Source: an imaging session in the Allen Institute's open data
# One picture, four waves: how visual cortex fills the time between familiar images

A picture shown for a quarter of a second kept this mouse's primary visual cortex busy for three times as long. One set of neurons fired as the picture appeared. A second built up while it stayed on, and a third fired when it vanished. After a pause, a fourth set became active in front of a blank grey screen, and its membership depended on which picture had just gone.

The mix of these four waves shifted with depth, and they treated repetition differently. The response to a picture's arrival nearly halved after a single showing, while the response to its departure hardly changed. Halfway through the hour the mouse stopped working for its rewards, and all four waves carried on.

## The circuit and the experiment

Primary visual cortex (V1) receives signals from the eye by way of the thalamus. That input arrives mainly in layer 4 and lower layer 3, and passes up to the rest of layer 2/3. Layer 1, at the surface, holds a few inhibitory cells among fibres from other brain areas.

This session followed 2,678 cell bodies in a column of V1 400 µm wide, in eight planes from 38 to 328 µm deep. The mouse, a 16-week-old female, made the calcium indicator jGCaMP8s in excitatory and inhibitory neurons alike, so the two cannot be told apart here. The indicator was tethered to ribosomes, which confines it largely to cell bodies. Activity is given as the percentage rise in fluorescence above a cell's baseline.

The mouse was in the last training stage of a change-detection task. One of eight familiar photographs appeared for 250 ms, followed by 500 ms of grey, over and over. After a run of typically 12 showings the photograph changed, and a prompt lick earned water. The hour held 4,799 showings and 284 changes. Five minutes of grey came before and after, and a short film ended the session. The mouse fidgeted but ran for only 1% of the time.

Each cell was sampled about every 105 ms. The samples fell at a different moment on each showing, so hundreds of showings together reveal much finer timing. Absolute latencies are uncertain by a few tens of milliseconds, and differences between them are more trustworthy.

## 1. Each image sets off four waves

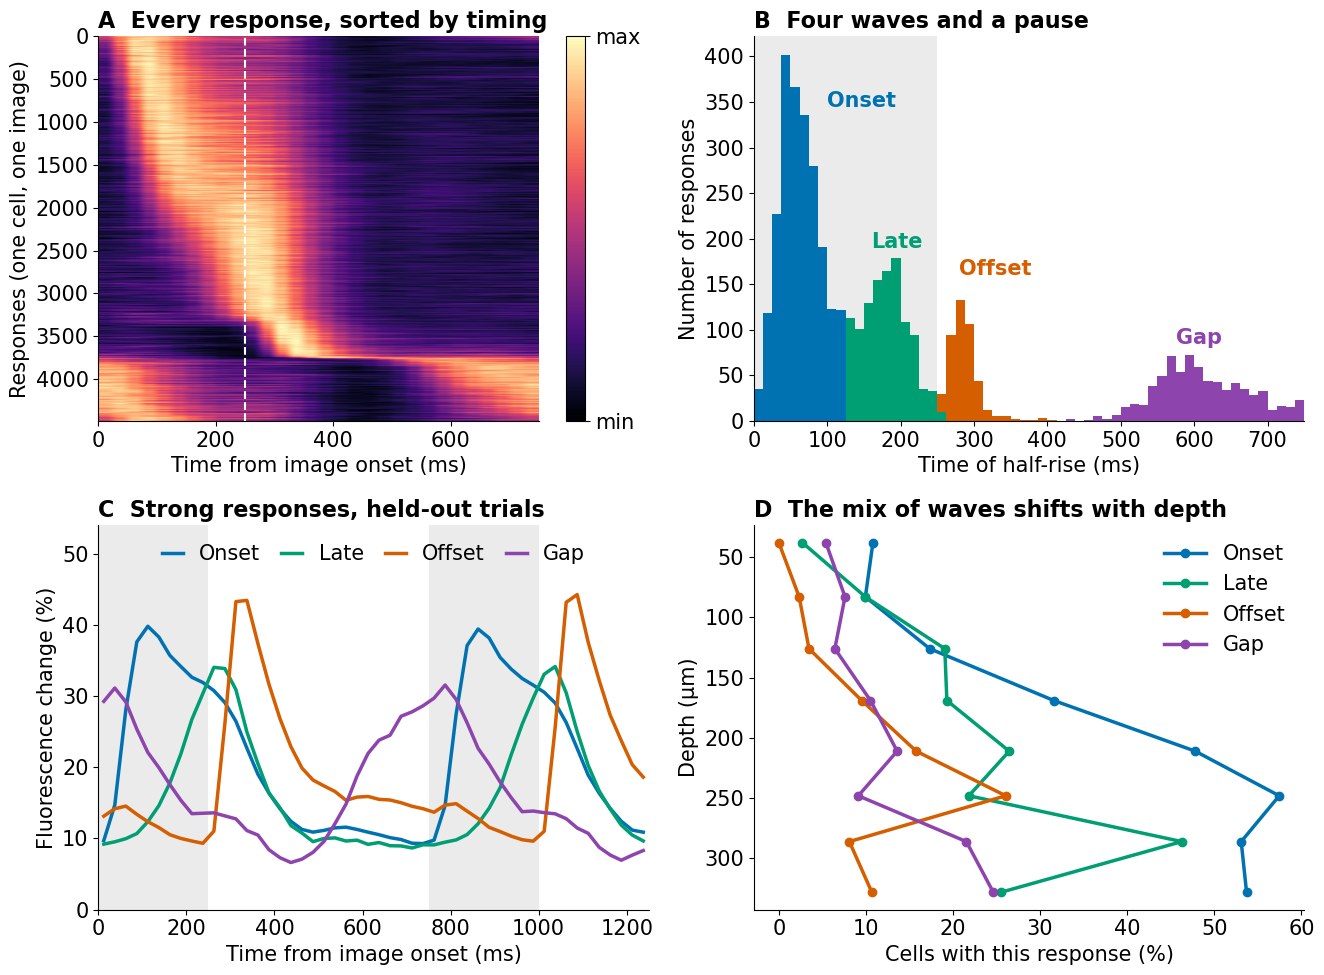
*Responses to repeated images. Shading marks the image, and the dashed line in A marks its end. The order in A and the groups in C come from different trials than those displayed.*

Sixty-three percent of the cells gave a clear, repeatable response to at least one repeated image. Counting each pairing of a cell and an image separately, there were 4,562 such responses; with scrambled image times there were three. The moments at which they reached half their height formed four clusters.

Onset responses, 49% of the total, rose at a median of 62 ms. Late responses, 27%, rose at 185 ms and peaked just after the image ended. Offset responses, 10%, rose abruptly at 284 ms, just after the screen returned to grey. Then came a pause: fewer than 1% of responses rose between 350 and 480 ms, and average activity fell to its lowest point. Gap responses, the remaining 15%, rose at about 610 ms.

Strong responses identified in half of the trials fell in the same wave in the other half 94% of the time. They were four to seven times larger in the cell bodies than in the surrounding tissue, so background glow does not explain them. The boundary between onset and late responses is the least sharp, and some slow rises may reflect calcium accumulating during steady firing.

The waves are not four cell types. Two responses of the same cell shared a wave 60% of the time, against 33% by chance, so cells have a bias. Yet 202 of the 322 cells with an offset response gave an onset response to some other picture.

That switch fits the classical structure of a V1 receptive field, which has regions preferring light and regions preferring dark. A picture that matches the layout excites the cell on arrival. A picture with the opposite layout excites it on leaving. The late wave could reflect local excitation building as early inhibition fades, and the pause could be inhibition recruited by the offset. Both of those are guesses.

## 2. The fastest cells lie in a band near 250 µm

Responsiveness climbed steeply with depth. Repeated images drove 25% of cells at 83 µm, 52% at 169 µm and 83% at 286 µm. Only 5 of the 37 cells in layer 1 qualified. Deep cells were noisier, so clearer signals do not explain the trend, although silent deep cells may have been harder to find. A similar gradient is known for gratings (eNeuro, 2020; PMC7092962).

Timing did not follow this gradient. Onset responses were fastest at 211 and 248 µm, at about 50 ms, and took about 72 ms both at 126 µm and in the two deepest planes. The 126 and 248 µm planes were scanned simultaneously, so their difference cannot be a clock error.

Offset responses were concentrated in the same fast band. They appeared in 27% of cells at 248 µm, but in 4% at 126 µm and 9% at 286 µm. Over that last step of just 38 µm, the share of cells with late responses doubled, to 47%. Gap responses were commonest in the two deepest planes, in about 23% of cells, but they had no depth of their own. Among responsive cells they were as common at 83 µm as at 328 µm, and rarest at 248 µm.

Quick responses to both arrival and departure are what direct thalamic input should produce. The fast band may therefore mark the main thalamic entry zone in this column, with the slower cells above and below it depending more on cortical relays. No anatomy was available to confirm the layers.

## 3. Cells active in the gap carry the picture that has gone

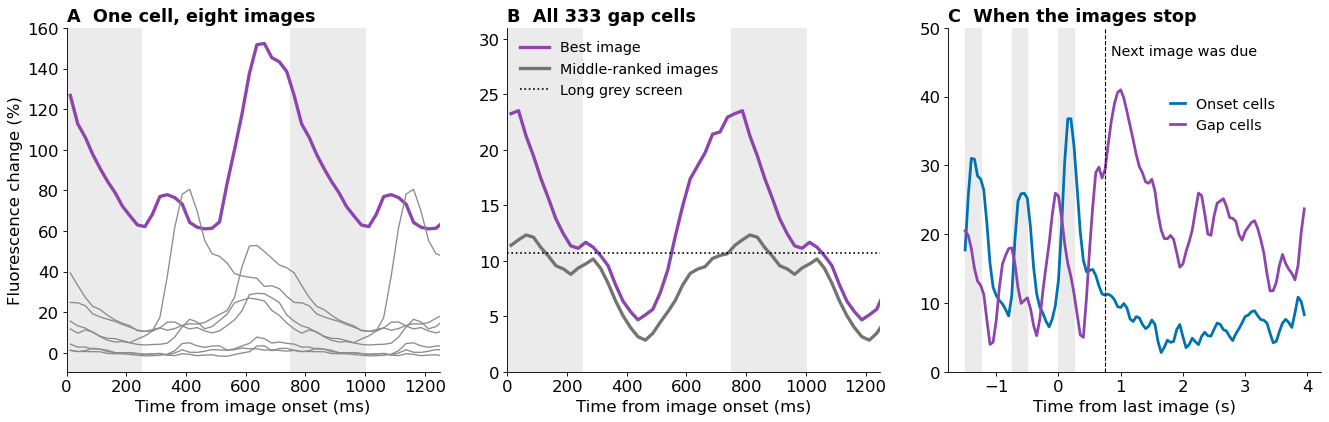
*A: an especially selective gap cell, with its best image in purple. B: all gap cells, with images ranked on separate trials. In both, the average cycle repeats after 750 ms. C: the single occasion on which the stream of images ended.*

Gap responses occurred in 333 cells, 12% of the population. After its best image, the average gap cell sank to 5% at around 440 ms, then climbed to 23% by the time the next image arrived. Leftover calcium can only decay, so this climb implies new firing. In 85% of gap cells its size depended on which image had been shown.

Two things seem to combine. First, these cells are active on a blank screen anyway. During the long grey periods they sat at 11%, against 4% for other responsive cells. After a middling image they were pushed down and simply returned to that level. Second, after their best image they overshot it twofold.

The overshoot was no replay of the visual response. A gap cell's best image in the gap agreed between separate sets of trials 65% of the time. It matched the image that drove the cell best while on screen only 14% of the time, close to the chance level of one in eight.

One sample of the gap cells near the end of the grey interval identified the preceding image with 90% accuracy on held-out trials, and 89% when the mouse was still. After just one showing of a new image, accuracy was already 77%. This does not single them out, because fading calcium also carries the picture. An equal number of other responsive cells did just as well, and all the remaining cells together reached 99%. Gap cells did lead in estimates of fresh firing during the gap, which named the image 66% of the time, against 52% for an equal number of other responsive cells.

When the task ended and no further image came, the gap cells for that last picture kept climbing. They peaked about 1 s after its onset and then subsided. This happened only once, 3 s after a reward, but it suggests that the next image normally cuts short a longer after-response.

Other work offers precedents. Brief flashes evoke a delayed, orientation-selective reactivation in mouse V1 (PLoS Biology, 2015; PMC4537103). Ramps between stimuli occur even in naive mice, and look more like relaxation than prediction (Science Advances, 2026; PMC13496207). Inhibitory cells of the VIP class are suppressed by familiar images and ramp up when one is omitted (eLife, 2020; PMC7043888), so some gap cells may be of that class. For the selective majority, my guess is a rebound from image-specific suppression, or a cortical response to a retinal afterimage. Nothing here shows that the mouse used it as a memory.

## 4. Arrival adapts mostly in one step, while departure barely adapts

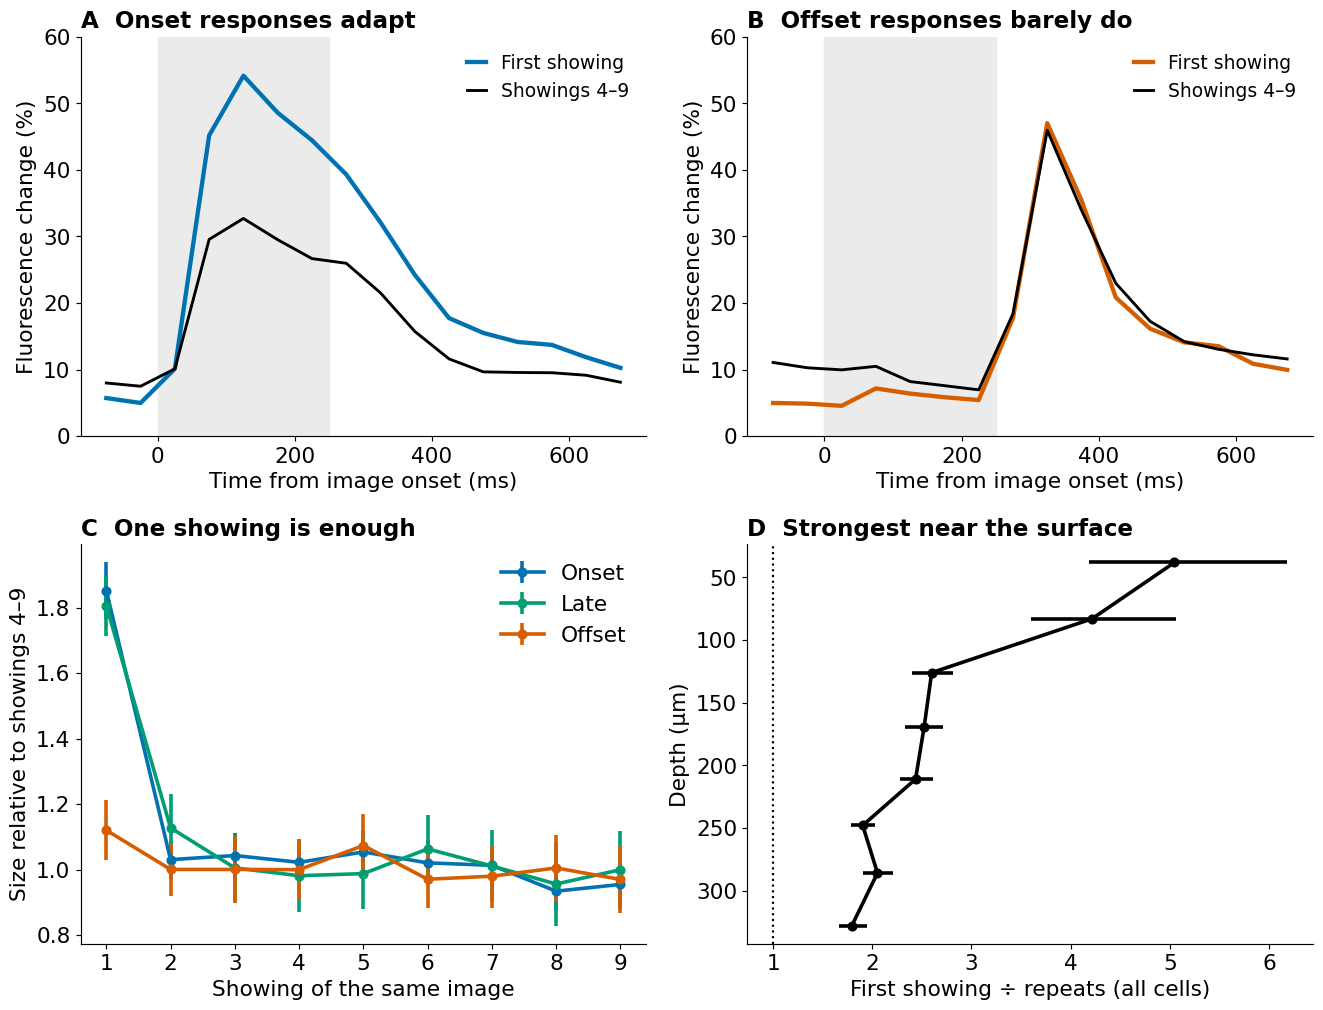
*First showings after a change, compared with later showings of the same image. Bars are 95% confidence intervals.*

As expected in this task, a changed image drove V1 harder than a repeated one. The average cell rose 7.6% above its pre-image level, against 3.4%. Fifty-one percent of cells significantly favoured the change, and 0.5% favoured the repeat. The difference was present within about 75 ms, long before any lick.

The four waves did not share it equally. Onset responses were 1.85 times larger on the first showing than on showings four to nine (95% interval 1.77 to 1.94). Late responses were 1.81 times larger. Offset responses were only 1.12 times larger (1.04 to 1.21), and gap responses showed no consistent advantage for the first showing. The contrast held within the 73 cells that had strong responses of both kinds, where onset responses gave a ratio of 1.50 and offset responses 1.10.

Gap cells did signal a change, but while the new picture was on screen. After a gap cell's best image, a repeat pushed it back down to 14%, whereas a different picture lifted it to 30%. Nine in ten gap cells showed a difference in this direction, even when the mouse did not lick.

Most of the adaptation took one exposure. By the second showing, onset responses were within 3% of their size on showings four to nine. Long runs trimmed them slowly, by a further 15% from the twentieth showing on. They also recovered quickly. An image that returned after 8 to 15 s evoked 94% of its usual first response.

The relative advantage of the changed image grew toward the surface. It was 1.8-fold at 328 µm, 2.5-fold at 169 µm and four- to fivefold in the top two planes. Those top ratios rest on very small repeat responses, and fall to 2.6 when responses are measured from the preceding pause. Estimates of firing also gave a gentler gradient, from 1.5 to 2.5. In absolute terms a change added only 3 percentage points near the surface, against 4 to 6 between 169 and 286 µm.

Modelling of this task favours short-term synaptic depression as the store of the previous image (PLoS Computational Biology, 2021; PMC8480767). Depression that compounds at each synapse could explain the stronger adaptation above the fast band, though not its weakness in the slow cells below. The offset wave adds a constraint. It recurs every 750 ms, just like the onset wave, so neither general fatigue of the cell nor equal weakening of every repeated input will do. One possibility is that inputs driven throughout the picture become depleted, whereas those that fire briefly at its end have time to recover.

## 5. The mouse quit, and the change signal stayed

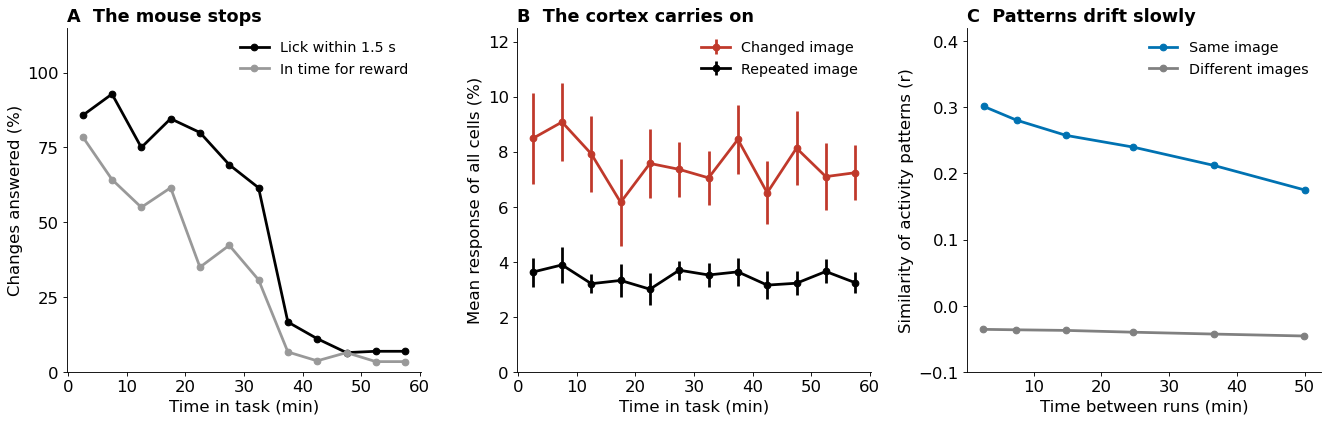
*Behaviour and population responses across the hour. Panel C compares activity patterns between runs of repeated images.*

In the first 30 minutes the mouse licked within 1.5 s of 79% of 107 changes, and caught 53% within the 750 ms allowed for a reward. Its performance was modest. It also licked that promptly at 19% of comparable repeats, and on 8 of 15 sham changes, when the picture stayed the same. After minute 35 it caught just 5% of 146 changes and spent long stretches motionless.

The population response hardly moved. Changes evoked 7.8% while the mouse worked and 7.5% after it stopped. Repeats evoked 3.5% and 3.4%. The pattern across cells told a change from the preceding repeat on 96% of showings in the first period and 91% in the second. It flagged 89% of the 164 changes that drew no lick at all, against 99% of rewarded ones. During the first 35 minutes, caught and missed changes evoked the same average response, to within about one percentage point, although the pattern was somewhat more distinct on caught ones.

Some things did shift. The climb of the gap cells was 22% smaller late in the session, and onset responses were 9% smaller, while late and offset responses held steady. Activity between images was higher after the mouse quit. But it had been just as high in the first ten minutes, when performance was best, so it is a poor marker of engagement.

In this animal, the change signal looks like a largely automatic product of the visual circuit. My guess is that the collapse in performance arose downstream, where that signal meets thirst and is turned into action. Because the mouse quit only once, motivation cannot be separated from elapsed time.

## 6. Preferences drift, while the picture stays readable

Seventy-four percent of cells responded differently to the eight images, including many whose responses were too small to assign to a wave. These cells kept the same favourite image in 65% of comparisons within one half of the session. Across the two halves, with equal amounts of data, the figure was 52%. Noise therefore accounts for most apparent switching, but not all. The 419 most strongly driven cells were steadier, with 77% keeping their favourite.

The population pattern changed gradually. Two runs of the same image correlated at 0.30 when less than five minutes apart, and at 0.17 when more than 45 minutes apart. Similarity also fell with time inside each half, so quitting was not the only cause. Even so, a readout fitted to the first half hour named the image correctly on 99.9% of repeats in the last 25 minutes.

The focal planes moved by 3 µm at most between start and end, too little to exchange one cell for another. Slow changes in excitability could produce this drift. So could changes in gaze or pupil size, which were not available. It need not mean that synapses were rewired.

## 7. Few cells fire strongly at once, and a new scene recruits others

Clear averages hide sparse single events. On a given repeat, only 3.2% of cells rose by more than three times their noise level. On a change 7.2% did, and on a blank screen 1.2%. The typical selective cell crossed that threshold on only 8% of the repeats of its favourite image. For any one picture, the most responsive 5% of cells supplied 40% of the summed response.

Large calcium transients, probably bursts of spikes, occurred 2.8 times a minute in the median cell during the task and 1.3 times a minute on grey. They typically reached 78% above baseline and fell by half in roughly a tenth of a second. The busiest tenth of the cells produced a third of them. Smaller events escape these counts.

Changing the scene changed who was active. At both the start and the end of the task, 22% of cells were more active during the image stream and 6% were more active on plain grey. That preference for grey was five times as common among gap cells as among the rest. The film then evoked a repeatable rise of more than 15% in 60% of all cells, against 32% for an equal length of repeated photographs. It did so in about 40% of the thousand or so cells with no clear response to any repeated photograph. Much of the quiet during the task therefore probably reflects narrow tuning and adaptation: eight still, repeated pictures sample little of what this column can signal.

## What this session adds

Larger responses to changed images, and sparse, selective firing, are well known. What this one column in one mouse adds is the structure inside each 750 ms cycle. The identity of a picture passes through four partly overlapping groups of cells, mixed differently at each depth, and is still present in fresh activity when the next picture arrives. Only the first two waves are much larger after a change, but the gap cells signal it too, by climbing further when a different picture arrives. V1 thus holds two traces of the recent past, a weakened response to what was just seen and an active after-response to it. Both outlasted the mouse's interest in the task, and whether either guides behaviour remains open.

